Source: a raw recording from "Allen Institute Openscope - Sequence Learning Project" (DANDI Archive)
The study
Head-fixed mice on a running wheel passively watch three 2 s natural movie clips (A, B, C: greyscale close-up footage of mice and their surroundings) while two-photon imaging covers four visual cortical areas at two depths each. Random-order sessions come before and after training sessions, in which A-B-C is repeated for 50 min, followed by 20 min of random order.

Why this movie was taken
It is one recording of many, not chosen for its content, and may be uneventful. It is an excerpt 12 min into a training session (A-B-C repeats 123-133 of 500; one earlier training session). Awake female mouse 688426, 146 days old, Cux2-CreERT2;Camk2a-tTA;Ai93(TITL-GCaMP6f); lateromedial visual cortex (LM), 265 µm deep. GCaMP6f in upper-layer excitatory neurons brightens when a cell fires. Left: fluorescence, fixed contrast. Right: same field as dF/F against each pixel's median in this clip, 0% black to +55% white; flickering speckle is noise. 142 frames, 0-59.32 s, about 0.42 s apart (4 raw frames averaged); 1.21 µm per pixel. Motion-corrected by the authors, smoothed; may be rotated or mirrored. Clips run back to back: A from -1.2 s, B from 0.8 s, C from 2.8 s, repeating every 6 s. Running speed is 0 cm/s throughout.

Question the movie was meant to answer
Do cortical neurons come to predict a learned sequence, and is any such prediction common to several visual areas?

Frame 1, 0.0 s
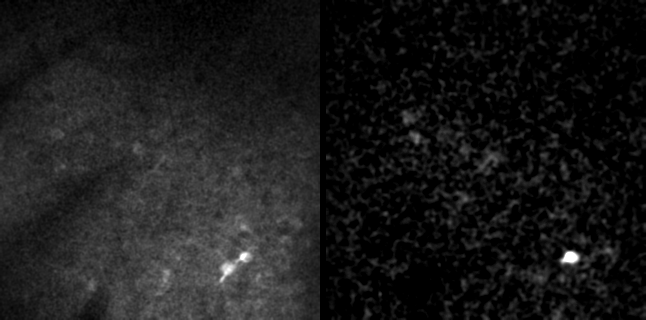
The excitatory neurons here lie in upper-layer cortex of LM, a higher visual area that receives much of its input from primary visual cortex. When one fires, voltage-gated channels admit calcium, GCaMP6f binds it and brightens, and the signal decays over a few hundred milliseconds as calcium is cleared. Each frame therefore reports recent spiking, not single spikes. Sensory drive, local recurrent excitation, inhibition and feedback together set which cells fire. After more than a hundred repeats of A-B-C in this session, the experiment asks whether the circuit now anticipates the next clip, as well as responding to the current one.

Clip A is about 1.2 s in, the mouse is stationary, and population activity is sparse, as is usual for upper-layer cortex. One cell is strongly active, far above its own median in dF/F. Its neighbour, with a process extending from it, is bright in raw fluorescence but absent from dF/F, so it sits near its usual level; steady firing or high indicator content could explain that. A few weak patches elsewhere may be small responses or neuropil, barely above noise. Dark bands are probably shadows of overlying blood vessels. One frame cannot show whether the active cell is responding to A, anticipating B or firing spontaneously.

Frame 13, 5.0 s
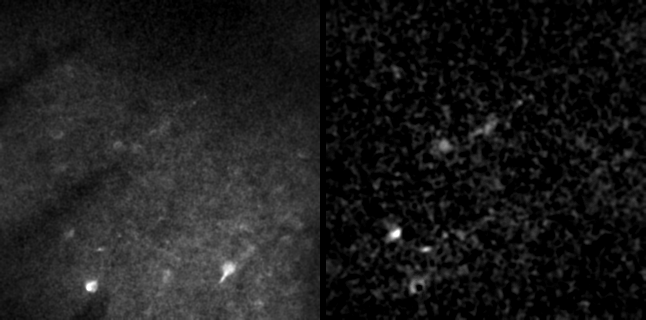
Different small sets of neurons take turns firing as the clips advance, so the circuit represents the movie with sparse, shifting groups. The cell that was active in A decays through the start of B. Two of the weak patches noted earlier sharpen into cell-sized signals by 0.4-0.8 s, so those were probably real responses.

During B, a cell near the bright pair and another across the field become active, along with an elongated process. Early in C almost nothing rises above median. Two mid-field signals then appear late in C.

The far cell that fired in B rises weakly at 4.2 s, is strongest at 4.6 s, just before A was due, and is already slightly lower at 5.0 s. A's onset therefore did not start it; late-C drive, anticipation or spontaneous firing could explain it, and it does not follow one clip alone.

A neuron beside the vessel shadow leaves its quiet level at 4.6 s and is strong in raw fluorescence at 5.0 s, while a punctum about 45 µm away lights up in the same frames. Its core stays dark in dF/F, either because its own median is high or because calcium in the core lags the rim.

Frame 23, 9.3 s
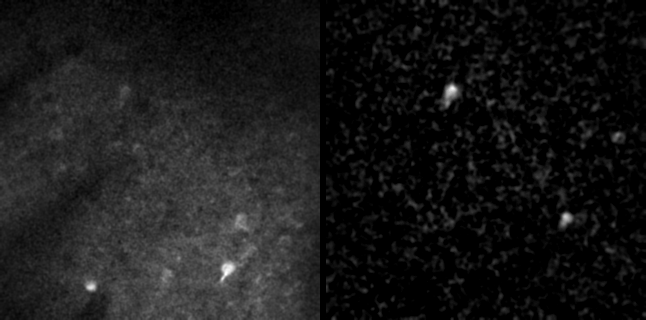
The active group turns over again, and its members do not simply repeat the previous cycle. The far cell that fired around the C-to-A change fades over about a second. A mid-field cell stays elevated until 6.3 s, longer than GCaMP6f decay alone should allow, so it probably kept firing through A. No cell near the bright process-bearing neuron matches the strong response seen at this point in the last A; only a weak signal appears there.

The vessel-side neuron dims to 5.9 s, turns upward at 6.3 s and peaks at 6.7 s, as A ends, with its neighbouring punctum lit again. It then declines through B, so B did not start this second burst. It stays well above its quiet level of the first seconds, which means its clip median is already an active state.

A scattered set of cells is active by 7.2 s and mostly quiet by 8.0 s. At least two of them were already rising at 6.3-6.7 s, so this brief co-firing began in late A and others joined in B.

Another neuron begins rising at 8.4 s, late in B, and is strong with its process 0.5 s into C, when a cell near the process-bearing neuron also fires. This phase was nearly silent last cycle. The early start could be anticipation, a late response to B or spontaneous firing; only recurrence across cycles would favour a clip-linked signal.

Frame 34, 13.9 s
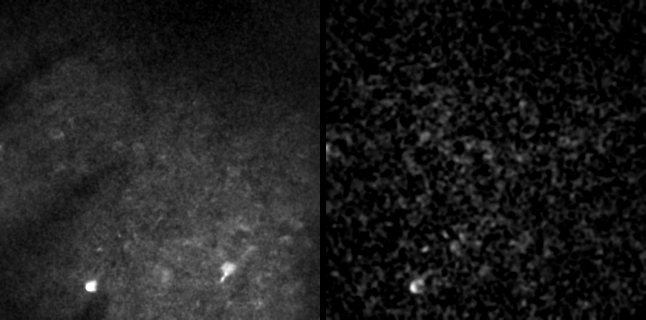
As C gives way to A and then B, firing passes through another series of different cells, with little sign yet of a fixed sequence. The neuron that rose late in B stays strong to 10.1 s and is weak by 10.9 s, so it probably fired through much of C. A's onset then recruits no strong response, and the far cell that was active around the previous A onset does not repeat, which weakens an A-linked or anticipatory account of it.

About 1 s into A, a compact mid-field neuron flashes strongly and loses about two thirds of its signal within 0.4 s, consistent with a brief burst and GCaMP6f's fast decay.

The vessel-side cell sinks almost to its quiet level through A, then is bright 0.2 s into B and brighter by 13.9 s. This is the first of its bursts to begin in B; the others began near the C-to-A change and in late A, so its phase is not fixed. The same punctum and fine neurites light up at 13.0 s, as with its earlier bursts, so they are probably its own dendrites. The faint mottling at 13.9 s may be neuropil activity.

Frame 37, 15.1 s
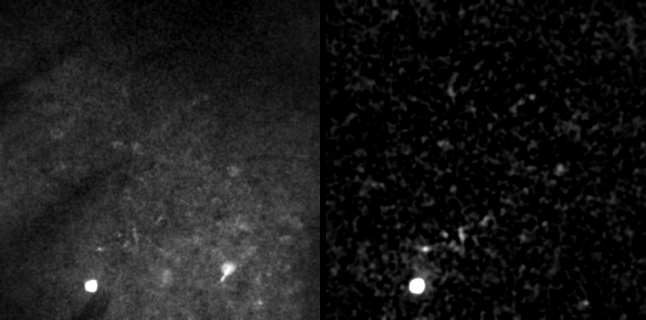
The vessel-side neuron moves from moderate firing to a strong burst as B gives way to C. Its soma stays moderately raised through late B, then within 0.4 s the whole cell body, including the core that was dark in dF/F, exceeds the display ceiling 0.3 s into C. Such a fast rise implies a volley of spikes, with calcium entering faster than it is cleared.

The nearby punctum and neurite fragments fade after 13.9 s while the soma holds, and light up again with this new rise. They have now lit with each of its four rises, as expected of dendrites filled by backpropagating spikes and cleared faster than the soma; in other pyramidal cells such spikes do raise calcium in basal dendrites (PMC5504123). No continuous link is visible in this plane.

The timing fits a fast response to C's onset as well as continuing B drive or spontaneous bursting, and argues further against B selectivity. No comparable burst was noted at the two earlier C onsets, so a learned signal is unsupported. The rest of the population remains nearly silent.

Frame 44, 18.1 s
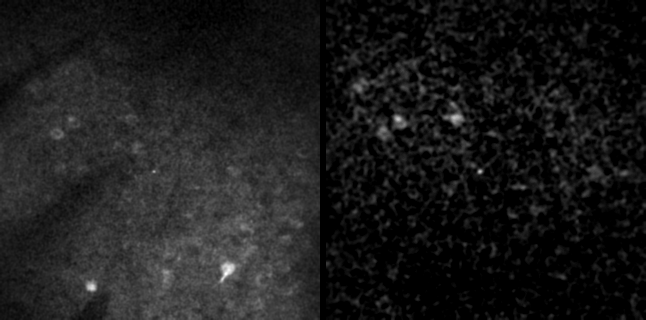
The vessel-side neuron winds down from its burst as C runs out, while firing passes to cells elsewhere. Its soma still exceeds the display ceiling at 15.6 s, is bright at 16.0 s and is near median by 16.8 s, as A begins; it dims further by 18.1 s. A decay this slow probably reflects spikes continuing into C and a large calcium load. Its putative dendrites have largely faded by 15.6 s, which fits faster clearance in thin processes. It does not burst in this A, as it had not in the last one, but it did late in the A before that.

A mid-field cell responds briefly at 15.6 s. Another neuron, beyond the vessel shadow, rises by 16.0 s and stays unevenly raised across the C-to-A boundary until about 18.1 s, so clip onset did not start it. A tiny punctum persists from 17.2 s, probably a bouton or a dendrite in cross-section.

At 18.1 s, 1.3 s into A, three cells brighten together, suggesting shared drive; the mottling around them is probably neuropil activity.

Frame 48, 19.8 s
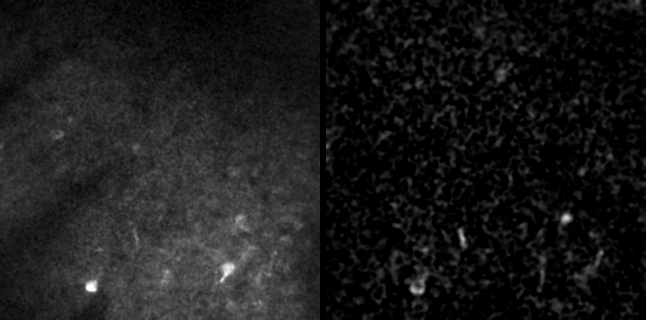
The three neurons that brightened together late in A soon part ways, so any shared drive was brief. The one with a short process peaks at 18.5 s and has fallen by half 0.4 s later, a short burst. The neighbouring pair, about 26 µm apart, stays active into B: one cell peaks at 18.9 s, the other holds through 19.4 s, and both are near median by 19.8 s. Since they were already rising during A, B's onset did not start them; late A drive, anticipation or spontaneous firing all remain possible.

At 19.4 s, weak signals appear in several scattered cells, and by 19.8 s one near the process-bearing neuron is strong.

The vessel-side neuron, dim until 19.4 s, then brightens about 1 s into B, its second burst to begin in B, later in the clip than the first. Its punctum and neurite segment light up with it, again fitting its own dendrites. The quick loss of the pair's signal fits GCaMP6f decay once they stop firing.

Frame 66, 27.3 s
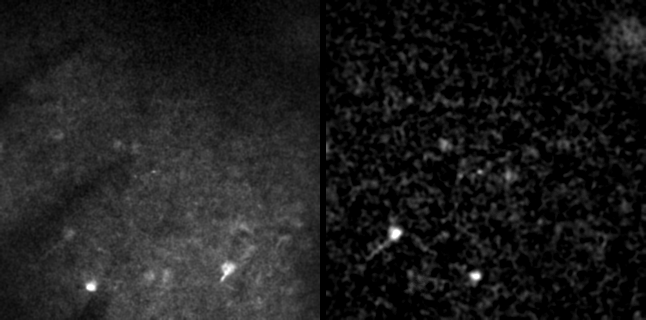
The vessel-side neuron keeps firing at new phases, and two other groups come and go around it. At 20.2 s, 1.4 s into B, it peaks together with three cells around the process-bearing neuron, one lit along its process. The group has mostly faded by 21.0 s, and almost the whole population is silent by 22.3 s.

The vessel-side neuron then bursts by 22.7 s, within a frame of A's onset, and stays past the display ceiling until about 24.0 s. It is still strong as B begins and only slightly above median 1.3 s later. So early a start makes a pure A response unlikely. Its punctum and neurites brighten strongly at 22.7-23.1 s and are gone by 24.0 s while the soma is still at the ceiling, as expected if thin dendrites clear calcium faster.

Two cells fire briefly late in A at 24.0-24.4 s. One is the cell that dominated at 0.0 s, at a similar point in A, but it did not fire strongly in the three intervening A clips.

One mid-field cell begins late in B and is still strong 0.5 s into C, so C did not start it. By then the far cell seen at 1.7 and 4.6 s is strong with its process lit, its third clip phase. Learned prediction remains unsupported.

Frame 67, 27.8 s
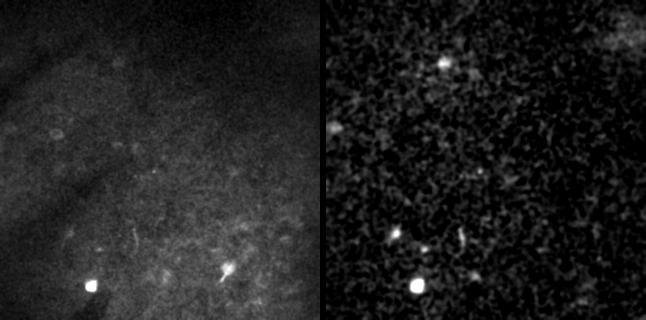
The vessel-side neuron fires another strong burst, its second to begin during C. Only slightly above its median 0.5 s into C, its soma exceeds the display ceiling by 1.0 s, so a volley of spikes probably loaded it with calcium within one frame interval. Its burst at 15.1 s came only 0.3 s into C, and the last one began around the C-to-A change. This timing does not suggest a fixed onset response or a learned prediction, though C could still be raising its firing probability.

The nearby neurite and punctum light up with the soma once more, strengthening the idea that they are its dendrites.

The two neurons active earlier in C decline: one has lost nearly half its signal, while the other keeps a bright soma but loses most of its process signal, probably through faster dendritic clearance. Two distant cells brighten, one of them strongly, as activity passes to another sparse group.

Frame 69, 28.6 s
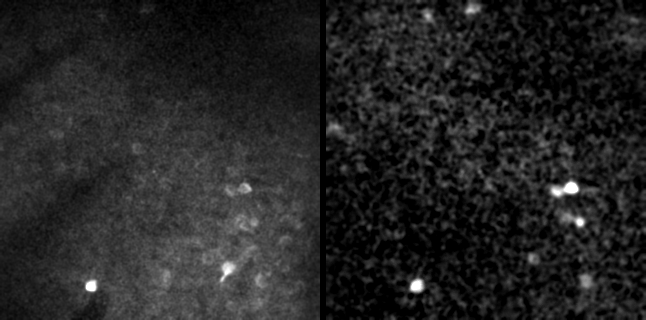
A local group of neurons becomes active together as C ends, the densest co-firing so far. Two adjacent cells and one or two just beyond them begin to rise weakly at 28.2 s, 1.4 s into C. By 28.6 s three are strong, and others near the process-bearing neuron rise moderately, all within roughly 120 µm. Such clustering suggests shared input or local recurrent excitation. The activity is not purely local, though: two cells at the far edge of the field rise with them, and diffuse signal grows across the whole field, with mean fluorescence up by about 8%, probably neuropil activity from many axons and dendrites.

Because the rise began before A was due at 28.8 s, A's onset did not start it. Late-C drive, anticipation of A and spontaneous co-firing all remain possible; recurrence late in later C clips would separate clip-linked from spontaneous firing.

The vessel-side neuron stays at the display ceiling at 28.2 s and is only slightly reduced by 28.6 s, so it probably kept spiking after its burst. Its putative dendrites halve by 28.2 s and are gone by 28.6 s, clearing sooner than the soma.

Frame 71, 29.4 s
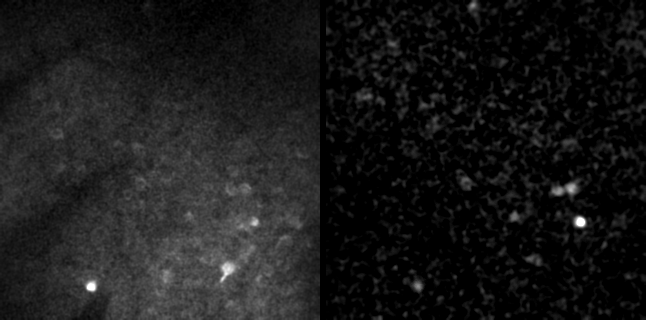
The co-active group breaks up as A begins, with one neuron firing on while its neighbours fall quiet. The adjacent pair is still strong at 29.0 s and has lost roughly half its signal by 29.4 s, at a pace consistent with calcium clearance after most spiking has stopped. The compact cell just beyond them instead brightens across A's onset and stays near the display ceiling 0.6 s into A, so it probably kept spiking. Late-C drive, anticipation or shared spontaneous input could have started the group, and A may have prolonged this one cell's firing.

The vessel-side neuron falls in steps over about 0.8 s, clearly lower at 29.0 s and only moderately above median by 29.4 s. Its bright area was already shrinking at 28.6 s, before A was due, so A did not start the decline. Tapering spikes and calcium clearance explain it without suppression by A.

A short neurite lights up only at 29.0 s, the same process that flashed at 1.7 s, so it is probably a brief dendritic or axonal calcium event. The diffuse neuropil-like signal subsides by 29.4 s.

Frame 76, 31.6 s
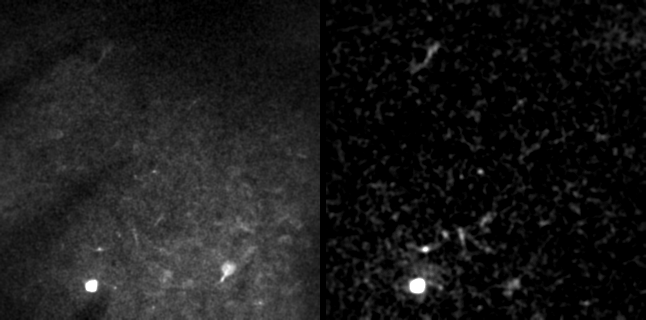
The population falls almost silent through the second half of A, then the vessel-side neuron fires as B begins. The compact cell that had outlasted its group fades at 29.9 s and is gone by 30.3 s, consistent with calcium clearance once spiking stops, so A did not sustain it for long.

The vessel-side neuron, dim until 30.7 s, rises 0.3 s into B and exceeds the display ceiling by 0.8 s, probably as successive spikes add calcium. This is its third burst to begin in B, out of six B clips. B may bias its firing, but its bursts in A, in C and around the C-to-A change argue against selectivity or learned prediction.

The neighbouring punctum and neurite return with the soma, and more fragments appear in an arc around it, which outlines a dendritic tree crossing the imaging plane. A process far across the field also lights up at 31.6 s and probably belongs to another neuron.

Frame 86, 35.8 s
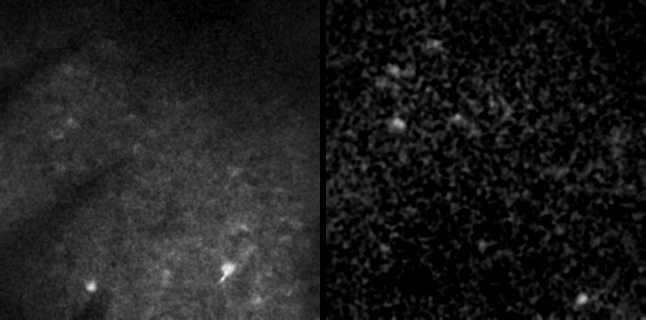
The vessel-side neuron winds down across B into C, and firing passes to other small groups. Its soma stays at the display ceiling late in B, is falling at C's onset, is weak 0.9 s later and dims further in A, which suggests tapering spikes. Its dendrites have largely faded by 32.0 s, again ahead of the soma.

At 32.0 s, 1.2 s into B, two members of the group that co-fired late in the last C fire together again, joined by a cell elsewhere. The group can therefore be partly recruited in another clip, which weakens a C-linked or anticipatory account and fits shared input or recurrent coupling.

The far cell with a process, a neighbour of the vessel-side neuron, begins rising at 32.4 s, peaks around C's onset, then fades over more than a second. Since it rose before C, late B drive, anticipation or spontaneous firing remain possible.

A mid-field ring-shaped cell appears about 0.1 s into A, very early for a purely A-driven calcium rise, and remains weakly active at 35.8 s. By then several scattered cells are moderately bright together, probably through brief shared drive. Two of the three cells that co-fired late in A at 18.1 s are among them, now earlier in the clip.

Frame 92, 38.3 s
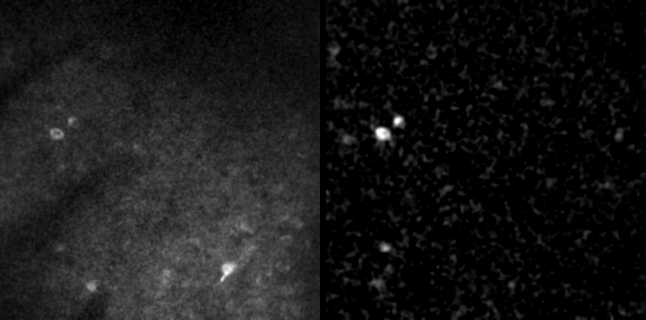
Firing collapses at the end of A, then restarts late in B in a closely spaced pair of neurons. Most of the scattered A group is gone by 36.2 s. One member fires on, then drops to near median by 36.6 s, when almost no cell rises above its usual level. B's onset brings little beyond isolated, mostly weak signals.

By 37.9 s, 1.1 s into B, that same last A cell fires strongly again, so it does not follow one clip alone. Its ring-shaped neighbour rises at 37.9 s and peaks at 38.3 s as the first cell starts to dim. These are the two cells, about 26 µm apart, that fired together across the A-to-B change at 18.1-19.4 s. Their repeated pairing at different clip phases suggests shared input or local excitation between them more than a clip-locked response. Both rose well before C was due at 38.8 s, so late-B drive, anticipation or spontaneous firing remain possible. Two more cells rise weakly across the vessel shadow.

The vessel-side neuron keeps dimming during B and fires no burst, which further weakens the case for a reliable clip response.

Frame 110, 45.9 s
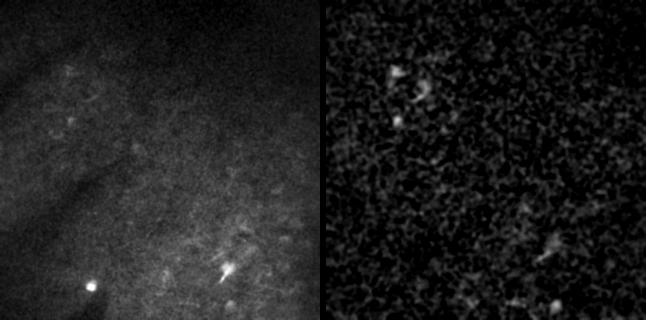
Firing thins early in C, passes to new groups late in A, and then the vessel-side neuron fires again in B. The ring-shaped member of the pair has mostly faded by 39.5 s apart from a flicker at 40.0 s, while its partner stays moderately active through C and into A at 41.2 s. A far-edge neuron rises at 40.4 s and peaks as A begins, too early to be an A response; late-C drive, anticipation or spontaneous firing could explain it.

By 42.1 s two cells near the process-bearing neuron are active, one of them a member of the late-C group. Several cells elsewhere fire briefly around 42.5-43.3 s, spanning the A-to-B change. The second of the two cells keeps returning to the display ceiling into C, a sustained spell of firing across three clips that no single clip drives.

The vessel-side neuron, at its quiet level late in A, is strong at 43.3 s, falling at 44.6 s and near its median 1.1 s into C. It has now started a burst in four of eight B clips, a loose bias at most. Its dendrites flash at 43.3 s and are gone by 44.2 s with the soma still at the ceiling, again fitting faster clearance.

At 45.9 s three weak signals appear beyond the vessel shadow, one apparently the smaller paired cell. The widespread mottling is probably neuropil activity.

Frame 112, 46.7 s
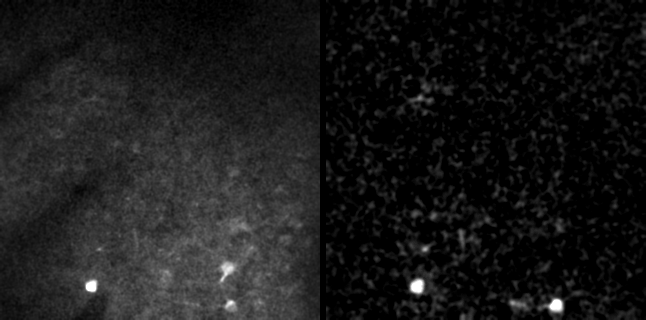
The vessel-side neuron bursts again, this time late in C, its third burst to begin in that clip. It is near median 1.1 s into C, moderately raised by 46.3 s and past the display ceiling at 46.7 s, probably as successive spikes add calcium. Its C bursts have now begun early, midway and late in the clip, so they mark no fixed moment. Because the rise began about half a second before A was due at 46.8 s, A did not start it; late-C drive, anticipation or spontaneous firing remain possible.

The cell near the process-bearing neuron that had fired since late A fades at 46.3 s, then also reaches the ceiling, perhaps through brief shared input. Meanwhile the far group beyond the vessel shadow dies away.

The punctum and neurite brighten clearly only at 46.7 s, when the soma reaches the ceiling, as expected if a stronger spike burst is needed to fill the dendrites. Another neurite, near the process-bearing neuron, lights up at 46.3 s and then fades, probably a separate brief event.

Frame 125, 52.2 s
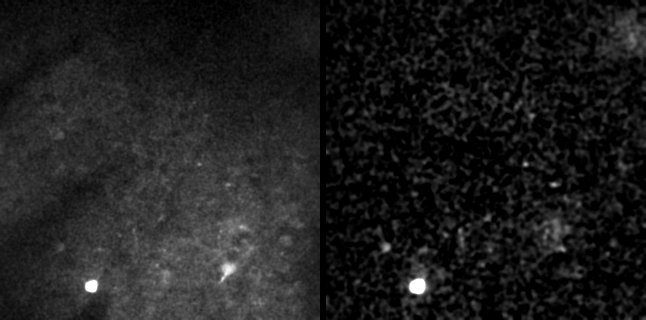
The vessel-side neuron falls silent through A and B, then bursts in C for the second cycle running. It and the cell near the process-bearing neuron are only weakly above median 0.7 s into A and have dropped out of dF/F by 48.4 s. The vessel-side soma keeps dimming in raw fluorescence, approaching its quiet level late in B, so this B brings no burst. It is strong 0.5 s into C and past the display ceiling by 51.7 s, probably through sustained spiking. It has now burst in four of nine C clips at varying times, so C may raise its firing probability, but spontaneous bursting fits as well.

A neighbour becomes weakly active in B by 49.6 s and persists into C, so C did not start it. A member of the earlier late-C group flashes at 49.2 s, early in B, and a distant cell responds briefly at 49.6-50.1 s.

The neurite and punctum return at 51.3 s with the soma, are brightest at 51.7 s and more than halve by 52.2 s while the soma stays at the ceiling, which fits dendrites that fill with the burst and clear sooner. Diffuse patches at 52.2 s are probably neuropil activity.

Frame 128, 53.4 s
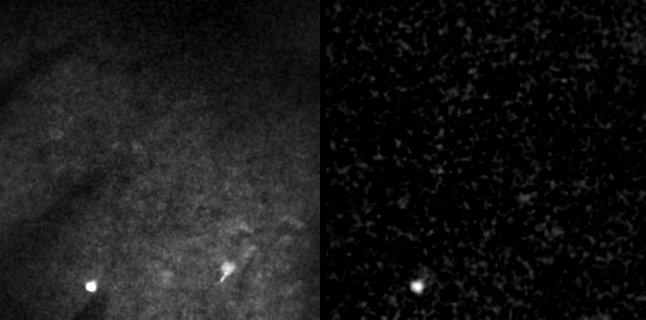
The vessel-side neuron winds down across the C-to-A boundary while the rest of the population goes quiet. Its dF/F signal is still past the display ceiling at 52.6 s but already slightly reduced, shrinks further 0.2 s into A, and by 53.4 s only the core remains very bright. Because the decline starts before A is due at 52.8 s, A's onset did not trigger it. The slow fall probably combines tapering spikes with clearance of a large calcium load. The decline around 29 s also began just before A and ran on after it, so neither case needs A to shut this cell off.

The faint haze beside the soma outlasts the distant puncta, so it could be a proximal dendrite, local neuropil or out-of-focus light from the soma itself. The diffuse patches and small puncta elsewhere fade by 53.0 s, probably through falling neuropil activity. A's onset recruits no clear new cell, giving no sign here of a reliable onset or predictive response.

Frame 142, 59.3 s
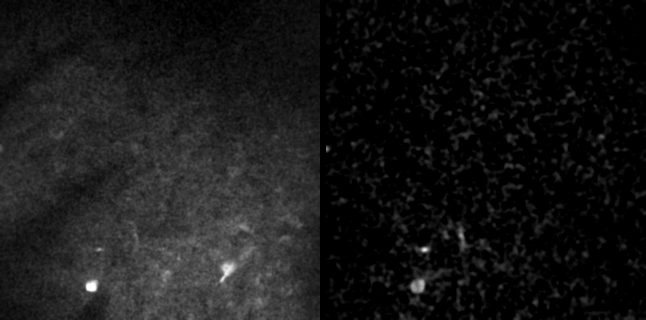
The vessel-side neuron goes quiet in A, fires again in B, stays low in most of C and then returns early in A, so it still keeps no dependable clip phase. Its soma finishes decaying to near its median by 54.3 s, is raised 0.7 s into B, peaks at 56.0 s and is lower at 56.4 s, then is low 0.4 s into C. The run of two C bursts does not visibly continue. It creeps up from 58.5 s and is clearly raised at 59.3 s, 0.5 s into A, so A is not consistently quiet either. It has now started a burst in five of ten B clips.

The same punctum and neurite segments return with the soma at 55.5 and 59.3 s but are absent at 56.4 s with the soma still raised. They have accompanied every clear rise of this soma and faded ahead of it each time, so they are very probably its dendrites.

Elsewhere firing stays sparse: the cell beside the process-bearing neuron that dominated at 0.0 s fires strongly late in B, one beyond the vessel shadows fires early in C, then a far-edge cell late in C that fades into A. This minute shows loose biases and shifting groups, but no reliable anticipatory response; more repeats and other areas would be needed.

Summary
Upper-layer excitatory neurons in LM combine visual drive, recurrent input and inhibition, and GCaMP6f shows the calcium that follows their spikes. Over about ten A-B-C cycles, activity stayed sparse: small, changing groups fired mostly for roughly 0.4 to 2 s and then faded, though one cell near the process-bearing neuron fired on and off from 42.1 to 47.5 s. Three cells brightened together late in A (18.1 s), and two of them, a neighbouring pair, fired together again late in B (37.9-38.7 s). The densest group formed late in C (28.2-28.6 s) with a field-wide rise in diffuse signal, and two of its members refired together in B at 32.0 s.

The most active neuron, beside the vessel shadow, began bursts or strengthened its firing in B (13.0, 19.8, 31.1, 43.3, 55.5 s), in C (15.1, 27.8, 46.3, 51.3 s), in A (6.3, 59.3 s) and within a frame of the C-to-A change (4.6, 22.7 s). Its slow declines probably reflect continued spiking plus calcium clearance. Near-silent periods, such as 22.3 s, separated active ones. Running was zero throughout, so locomotion does not explain these changes.

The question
This movie does not answer it. The best candidates for prediction are cells that rose before a clip change: the far cell at 4.6 s, the late-C group at 28.2-28.6 s, the pair late in B at 37.9-38.3 s, and the vessel-side neuron before A at 46.3-46.7 s. None recurred dependably at the same phase, and late-clip drive or spontaneous firing would look the same. The vessel-side neuron started bursts in five of ten B clips, not clearly more than chance for so few cycles. In V1, sequence training has been reported to raise activity when an expected stimulus is omitted (PMC10849505); no clip is omitted here. About ten repeats, visible change in few cells and 0.4 s sampling cannot exclude weak or distributed prediction. The excerpt also has no random-order or pre-training comparison and shows one area, so it says nothing about whether prediction is shared between areas.

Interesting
1. The vessel-side neuron fires in long bursts that cross clip boundaries at varying phases. It could be following internal state, such as arousal, more than the clips; high indicator content could also lengthen its decays. Confidence is moderate for weak clip locking and low for the cause. Test by regressing its activity on pupil size, facial movement and clip phase over all 500 repeats.

2. Two neurons about 26 µm apart fired together at 18.1-19.4 s and again at 37.9-38.7 s, at different clip phases, and part of the late-C group refired in B. They could be recurrently connected or share an input. Confidence is high for the pair's co-activity, moderate for the group's and low for mechanism. Test whether these sets recur in random-order and grey-screen periods, then stimulate one member holographically.

3. A punctum and an arc of neurites light up with every clear rise of the vessel-side soma and fade while it is still bright (22.7-24.0 s, 51.3-52.2 s). The same fragments follow this soma in recordings from the day before and a week later, so they are very probably its dendrites, not processes brought into focus by tissue movement. Somatic and dendritic calcium are also tightly coupled in V1 layer 5 cells (PMC6974354). Confidence is high for identity and moderate for faster clearance as the reason they fade first. Test with faster volumetric imaging and a structural label, asking whether any branch ever fires without the soma.

